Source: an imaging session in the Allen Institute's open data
# Strong patterns silence the busiest cells of the upper visual cortex

In this mouse, a bold moving pattern left the upper layers of the visual cortex less active than a blank screen did. After a brief opening burst, the summed activity of 635 excitatory neurons settled about 40% below its blank-screen level, mainly because a few very active cells fell silent. Yet the population reported the pattern's direction almost without error.

The explanation is an exchange of cells. A small group is busy when there is nothing to see, and many of its members signal very faint patterns. Strong contrast shuts this group down and brings in cells that are otherwise nearly silent. Other small groups respond to very fast motion, or to the moment when it ends. And once the mouse has rested for most of a minute, slow patterns often set the tissue oscillating at 4–5 Hz.

## The circuit and the experiment

Layer 2/3 of the primary visual cortex receives input from layer 4 and the thalamus and sends its output to other cortical areas. Its excitatory pyramidal cells fire sparsely, under the control of local inhibitory cells. Somatostatin interneurons inhibit the pyramidal cells, and VIP interneurons release them by inhibiting the somatostatin cells.

Here the calcium indicator GCaMP6f was targeted to upper-layer excitatory cells, using the Cux2 line, in a female mouse nearly four months old. Eight planes, each 400 µm square and 71 to 246 µm deep, were imaged 9.5 times a second for an hour. Cells that appeared twice were counted once.

The mouse had no task and was free to run, which it did on 47% of trials. It saw striped gratings drifting in eight directions, each for two seconds, with one second of grey between them. Two blocks varied contrast from 5% to 80% at a drift rate of 1 Hz. Two others varied the rate from 1 to 15 Hz at 80% contrast. Twenty-seven trials were blank, and six minutes of grey screen, during which the mouse sat still, divided the session. In all, 412 cells (65%) were tuned to the direction or orientation of the gratings.

"Activity" below means firing inferred from clear calcium transients. "Neuropil" is the mesh of labelled axons and dendrites between the cell bodies. Measurements come from this one session, and other studies are named where they are used.

## Contrast swaps the active cells

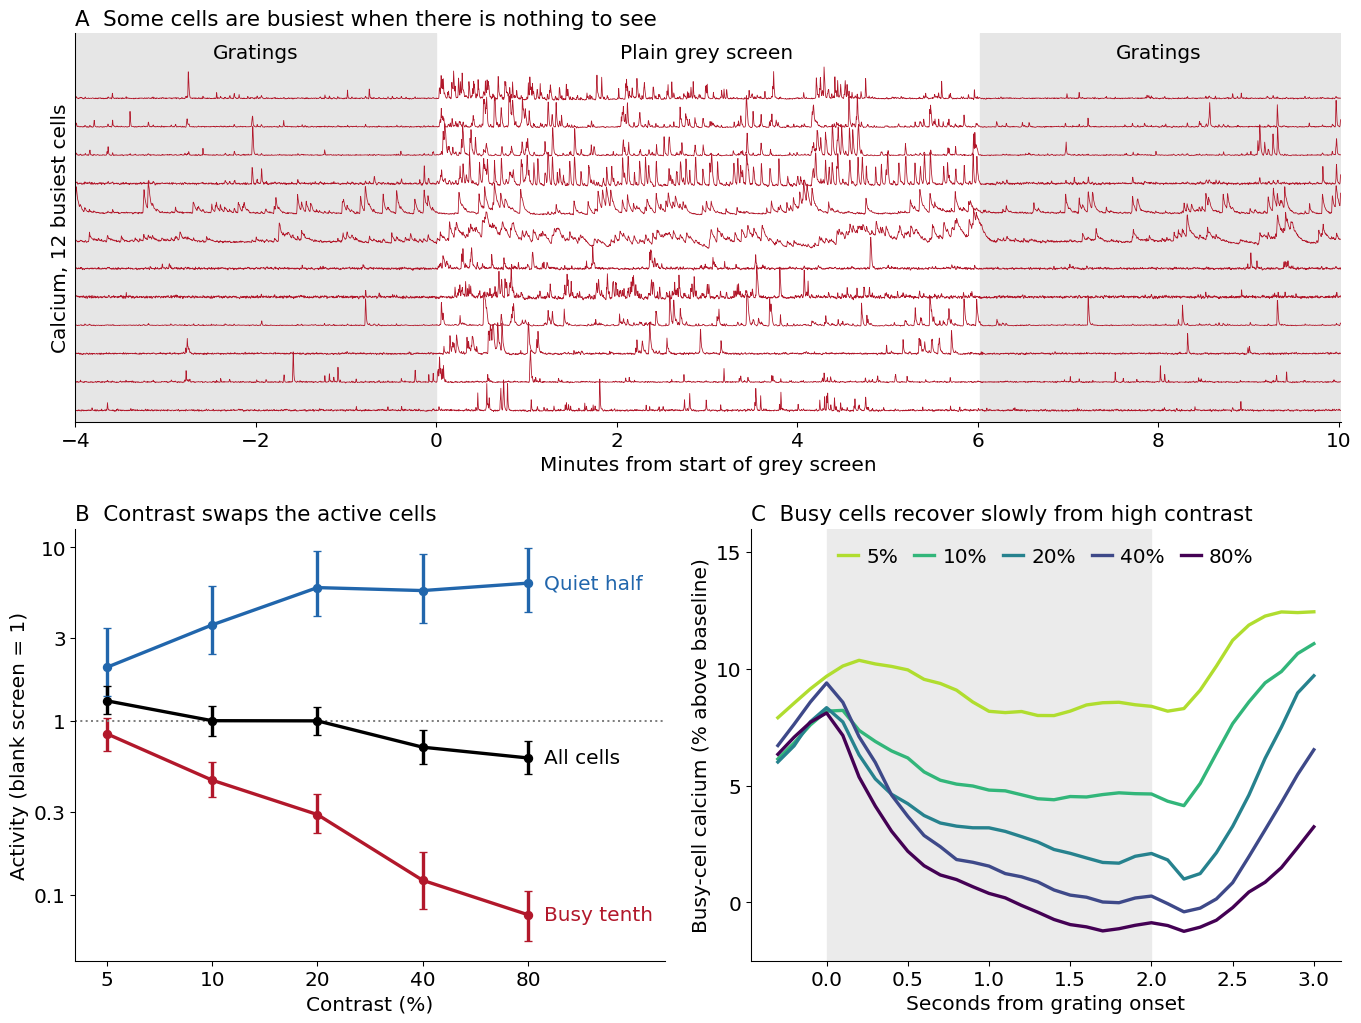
During the six grey minutes, activity was very unevenly shared (panel A shows the most active cells). The busiest tenth, 64 cells, typically produced four or five transients a minute. The quietest half averaged one every five to seven minutes. The busy cells were spread through all eight depths.

On the separate blank trials, these busy cells supplied 73% of all activity. Gratings suppressed them more deeply as contrast rose (panel B). From half a second after onset, their activity was 84% of the blank level at 5% contrast, 46% at 10% contrast and only 8% at 80% contrast (95% confidence interval 5–11%). At the highest contrast, 55 of the 64 lost more than half their activity.

The quiet half did the opposite. Its share of all activity rose from 5% on blank trials to 46% at the highest contrast. About 4% of cells were active on a given trial in either case, so what changed was which cells were firing. The newcomers did not make up the loss: summed activity was 1.3 times the blank level at 5% contrast and 0.61 times at 80%.

The silencing was equally deep during running and stillness, and in the early and late blocks. It showed in the cells' uncorrected fluorescence, and it extended well beyond the ten busiest cells. The fall in the total, however, rests on those ten. Without them, or with each cell weighted equally, sustained activity at 80% contrast matched the blank level, although the neuropil did dim by about 2%. The quiet cells' five- to sixfold rise applies only to clear transients, and shrinks to 1.2-fold if small, noise-like events are counted.

Inhibition is the probable cause. Millman and colleagues (2020, eLife), using similar gratings, found that VIP cells respond at low contrast and somatostatin cells at high contrast, and that layer 2/3 as a whole favours low contrast. This session adds that the cells which lose most can be picked out from their activity on a grey screen. They may be cells that sit close to threshold until inhibition is recruited. They could also inherit their suppression from the retina and thalamus, where some cells are known to be suppressed by contrast.

## Each cell covers its own range of contrast

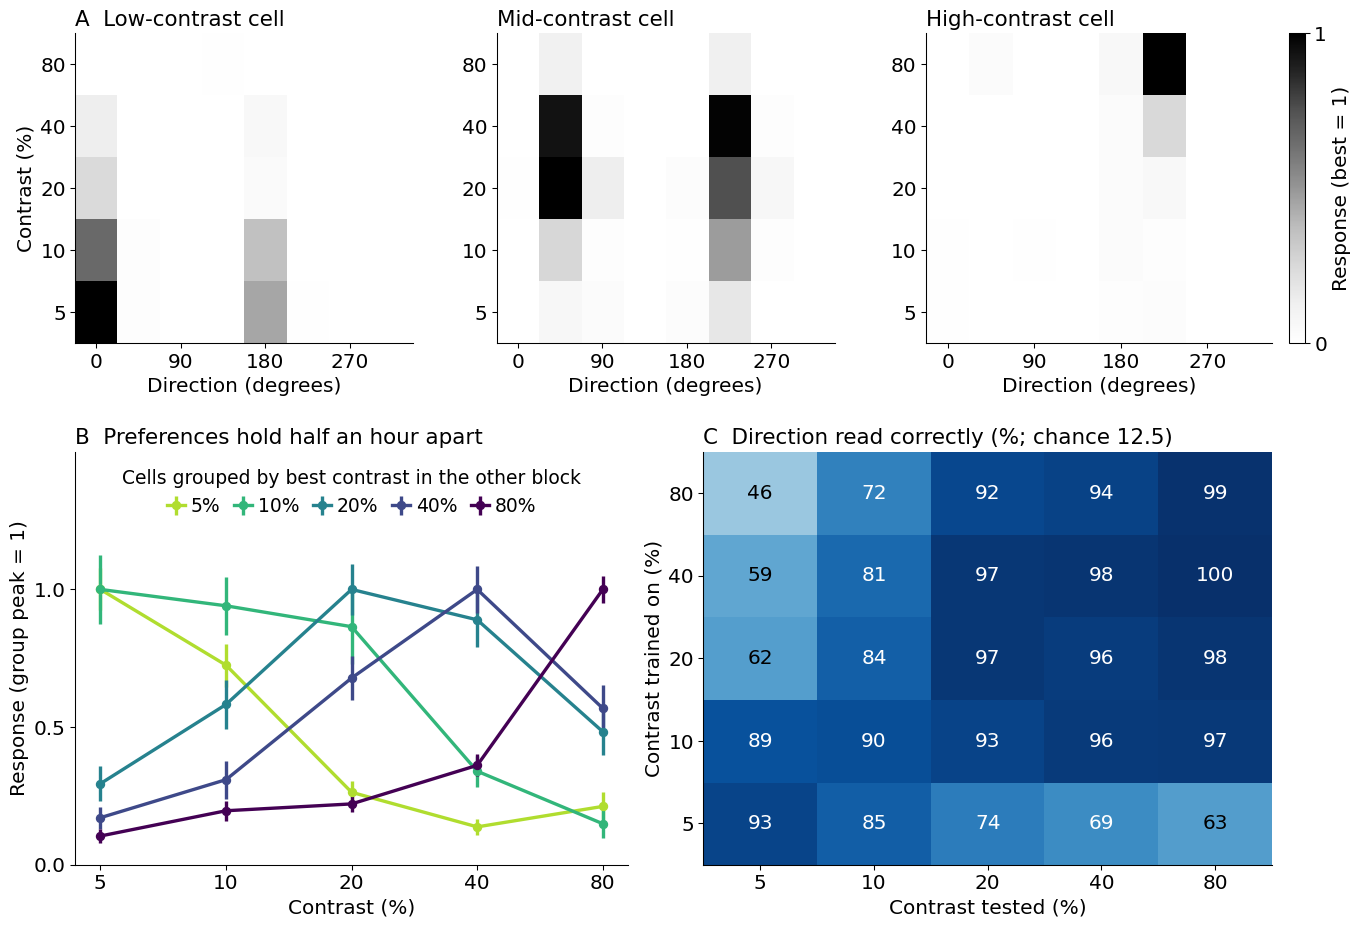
In the textbook account, a neuron's response grows with contrast and then levels off. Most tuned cells here did not respond best to the strongest grating (examples in panel A). Of 340 cells tuned in the contrast blocks, 34% preferred 5–10% contrast, 35% preferred 20–40%, and 30% preferred 80%.

These preferences held between two blocks half an hour apart (panel B). Cells that preferred 5% in one block gave only a fifth of that response to 80% in the other. Cells that preferred 20% fell away on both sides, to 29% of their peak at the lowest contrast and 48% at the highest. The low-contrast cells were truly excited, and not merely spared from suppression: a 5% grating in their best direction drove them to six times their blank level.

Grey-screen activity predicted where a cell fell in this range, with busier cells preferring lower contrast (rank correlation −0.44). Among tuned cells, 33 of 48 busy cells preferred 5–10%, against 28 of 149 quiet cells. Depth predicted nothing (correlation 0.01).

Together the cells kept direction legible throughout (panel C). A linear readout identified the direction, out of eight, on 93% of unseen trials at 5% contrast and 99% at 80%. But a readout trained at 80% scored only 46% on the faintest gratings. That is still well above chance, and 48 of the 97 cells tuned at 5% contrast were also tuned at 80%. The code therefore passes gradually through overlapping groups.

Millman and colleagues reported that layer 2/3 slightly favours front-to-back motion at low contrast. Assuming directions were labelled as in their study, that bias was not evident here: 53 low-contrast cells preferred roughly that direction and 48 the reverse.

A cell would acquire a preferred contrast if its excitation levelled off while its inhibition kept growing. Differences between cells in where inhibition overtakes excitation could then spread the population across the whole range. This is a plausible mechanism, but synaptic inputs were not measured.

## Suppression comes early and leaves late

At high contrast, calcium in the busy cells was already falling about 0.1 s after onset. Calcium in high-contrast cells reached half its peak at about 0.2 s, and summed activity briefly rose to 1.6 times the blank level. Their firing then faded, to 41% of its early value in the grating's last second. Low-contrast cells took about 0.4 s to reach half their peak and kept 86% of their early firing. The two groups began responding only about 0.1 s apart, so part of the gap is calcium accumulating during steadier firing.

Much of the difference in delay comes from the stimulus. Forty cells that responded at both 10% and 80% contrast showed the same shift, from about 0.4 s to 0.2 s. Faint input probably needs longer to reach threshold, and may also recruit less of the inhibition that cuts a response short.

Suppression outlasted the grating (panel C of the first figure). In the grey second after a 5% grating, the busy cells rebounded to 1.3 times their blank level. After an 80% grating they reached only 0.36 times. Drift rate mattered too. Fast and slow gratings both silenced these cells almost completely, yet the cells were 1.9 times as active after fast ones. A slow, strong pattern thus leaves something behind, perhaps lingering inhibition or adaptation earlier in the pathway.

Some of this reached the next response. Tuned cells responded 13% less after a high-contrast grating than after a low-contrast one, or 17% less allowing for running and slow changes over the session (p < 0.01). The loss appeared in both contrast blocks and was about a quarter in the high-contrast cells. It had faded by the grating after that. Repeating a direction did not weaken responses, so a strong pattern seems to turn down the circuit's general sensitivity for a few seconds, rather than tiring only the cells it drove.

## Fast motion has its own cells, mostly deeper down

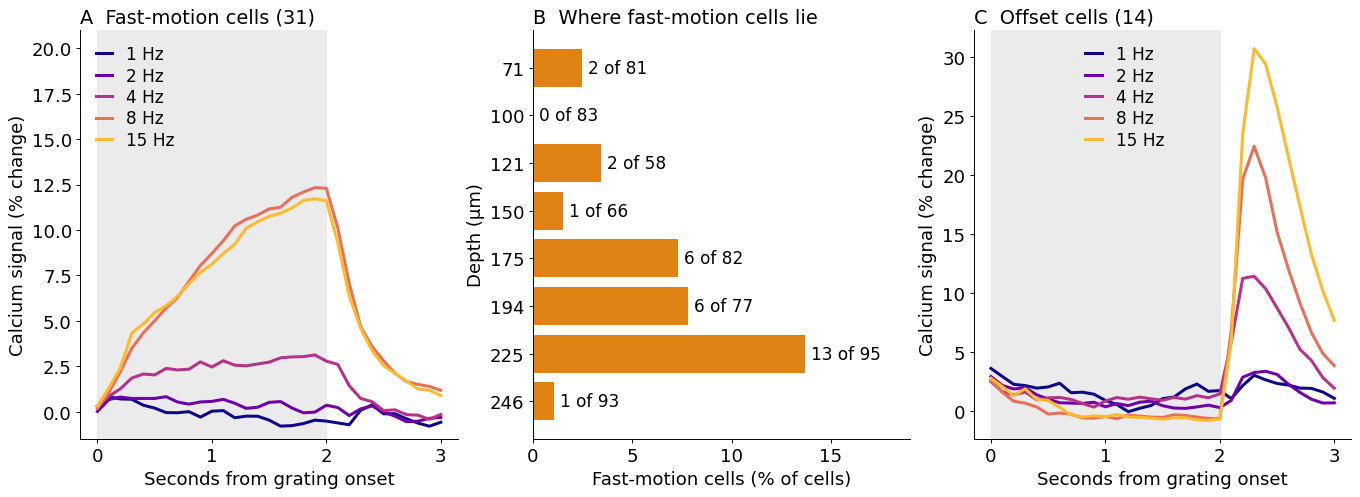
Of the 281 cells tuned in the drift-rate blocks, 124 preferred 1–2 Hz, 100 preferred 4 Hz and 57 preferred 8–15 Hz. Among the last group, 31 cells were reliably selective for fast drift, which here means 200–375 degrees per second (panel A, averaged over directions). Their typical response to slow gratings was 5% of their response to fast ones.

These cells were sharply tuned to orientation and between them covered all eight directions. Their best stimulus raised their fluorescence by a median of 47%, three times the figure for cells preferring 1 Hz. They also hardly tired. Their inferred firing was about as high late in the grating as early, so calcium built up for nearly the whole two seconds. Firing in the 1 Hz cells halved over the same period.

Unexpectedly, 25 of the 31 lay between 175 and 225 µm deep, and 13 of those in the plane at 225 µm (panel B). They made up 10% of cells in this band and 1.6% elsewhere, a concentration unlikely to be chance even allowing for the band being chosen afterwards (p about 0.001). The deepest plane held just one, although its share of tuned cells matched that of the plane above. The cells were scattered across the field, so they were not a few neurons seen repeatedly.

Weiler and colleagues (2022, Cerebral Cortex) showed that the inputs and responses of layer 2/3 cells change gradually with depth. One guess is that cells in this band receive a fast-motion stream that shallower cells lack. Whether the band has a real lower edge is less certain, because that rests on a single plane, where counting weaker responses raises the number to as many as six.

## A few cells announce that fast motion has ended

Fourteen other cells, 2% of the population, were nearly silent during fast gratings and tended to burst when the grating vanished (panel C). In the clearest cells the burst began a little over 0.1 s after offset. Its average size grew with the preceding drift rate, from a fluorescence rise of under 1% after 1 Hz to 10% after 4 Hz and 29% after 15 Hz. The same criteria found only five cells after slow gratings, two of them from this group.

The strongest cell fired after 89% of 15 Hz gratings and 15% of 1 Hz gratings. It produced no transient at all during the six grey minutes, so it signals the change to grey and not grey itself. The three strongest cells responded after every direction, which argues against a direction-specific motion aftereffect. They lay 100–121 µm deep, above the fast-motion band. The rest fired on only a minority of trials and occurred down to the deepest plane.

Two cells dominated these averages, supplying half of all activity just after a 15 Hz grating. But the surrounding tissue showed a matching reversal. Neuropil fluorescence dropped by 1.5% when a 1 Hz grating ended and rose by 1.7% when a 15 Hz grating ended. The sign flipped between 4 and 8 Hz.

A rebound from inhibition is a natural explanation. Fast gratings may drive broadly tuned inhibition that stops abruptly, whereas slow gratings leave the lingering suppression seen in the busy cells. The burst could equally be relayed from the retina or thalamus.

## A long rest lets slow gratings start a rhythm

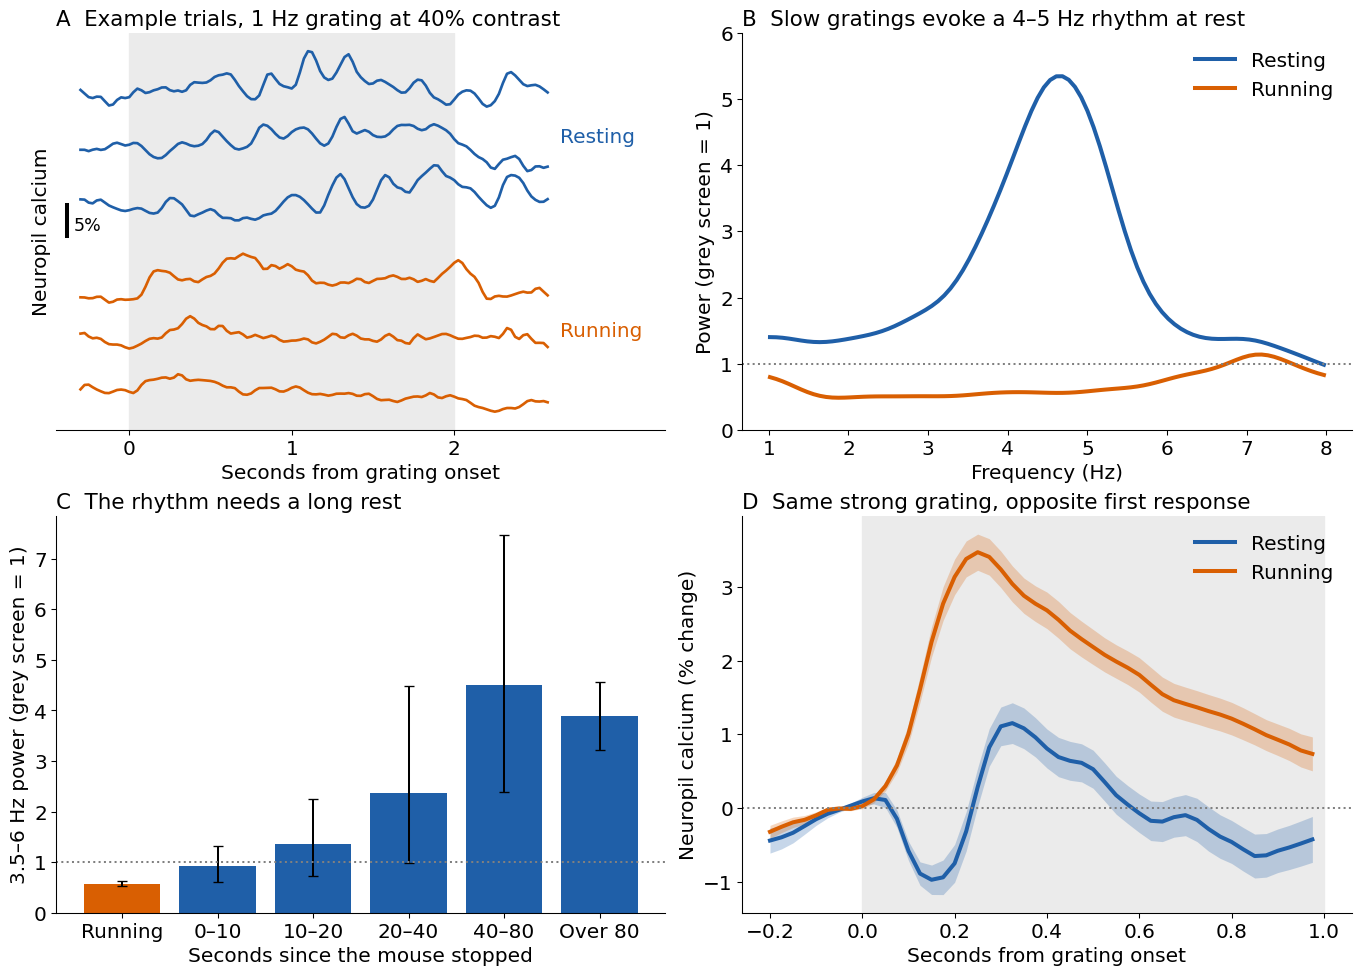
Running had its familiar amplifying effect. In the contrast blocks, sustained activity was about 1.9 times higher at low contrast and 1.6 times higher at high contrast, and the opening burst was 2.3 times larger. The sustained gain was only about 1.3 times in the drift-rate blocks, and it too shrinks if small events are counted. The less familiar change came during rest, meaning stillness more than 20 seconds after the last run.

In the resting mouse, gratings drifting at 1–2 Hz with at least 20% contrast made the neuropil oscillate at all eight depths (panel A shows clear examples). The planes, scanned in staggered pairs, together sampled it 38 times a second; single cells were sampled too slowly to resolve the rhythm. It peaked at 4.7 Hz (panel B). Power between 3.5 and 6 Hz was 3.9 times that on the grey screen, when the mouse was also still. During running it was 0.6 times. It exceeded the usual grey-screen range on 43% of resting trials and 1% of running trials.

Stopping was not enough (panel C). Within ten seconds of a run, power was still at the grey-screen level. It reached its full size after roughly 40 seconds, averaged over five long rests that differed widely. This slow build-up suggests declining arousal, although pupil size was not available to confirm it.

The circuit appears to set the frequency. Quadrupling the drift rate from 1 to 4 Hz moved the peak only from 4.3 to 5.2 Hz. The 4 Hz gratings evoked the largest rhythm, about six times grey-screen power, and 8 Hz gratings hardly evoked it. In the running mouse, 4 Hz gratings instead produced a weaker ripple at their own rate. Light from the screen would have followed the drift rate in both states, and movement artefacts should have been worse during running.

State also changed the first response (panel D). Just under 0.2 s after a strong 1 Hz grating appeared, the neuropil had brightened by 2.7% in the running mouse. In the resting mouse it had dimmed by 0.9% on average, and it peaked only after 0.3 s. The dip depended on the previous grating: it was 1.4% after one drifting at 4 Hz or faster, and only 0.2% otherwise. What rest consistently removed was the early rise.

Visually evoked 3–5 Hz oscillations are known from electrical recordings in mouse visual cortex (Einstein and colleagues, 2017, Journal of Neuroscience). They have been tied to the loop between thalamus and cortex (Nestvogel and McCormick, 2022, Neuron), and also to familiarity with a stimulus (Gao and colleagues, 2021, Journal of Neuroscience). This may be the same rhythm, perhaps a wave of inhibition followed by repeated rebounds. But Einstein and colleagues found theirs about equally often at high and low arousal, whereas this one all but vanished during running. Familiarity alone would not explain it either, since it came and went with rest while the gratings stayed the same.

## What this circuit appears to do

This patch of cortex represents the strength and speed of a pattern largely by which cells fire. Spontaneously busy cells carry much of the signal for faint patterns, quiet cells take over for strong ones, and small separate groups mark fast motion and its end. The summed sustained activity, dominated by a few busy cells, is a poor guide to how strong a pattern is.

The evidence is one hour in one mouse, with only a handful of long running and resting periods. Calcium imaging misses many isolated spikes, so a silent cell may still fire weakly. The gratings presumably filled the screen, and suppression by large stimuli is known to grow with contrast (Ayaz and colleagues, 2013, Current Biology). The cells silenced here might therefore respond well to a small, bold patch. No interneurons were identified, so every role given to inhibition above remains an inference.

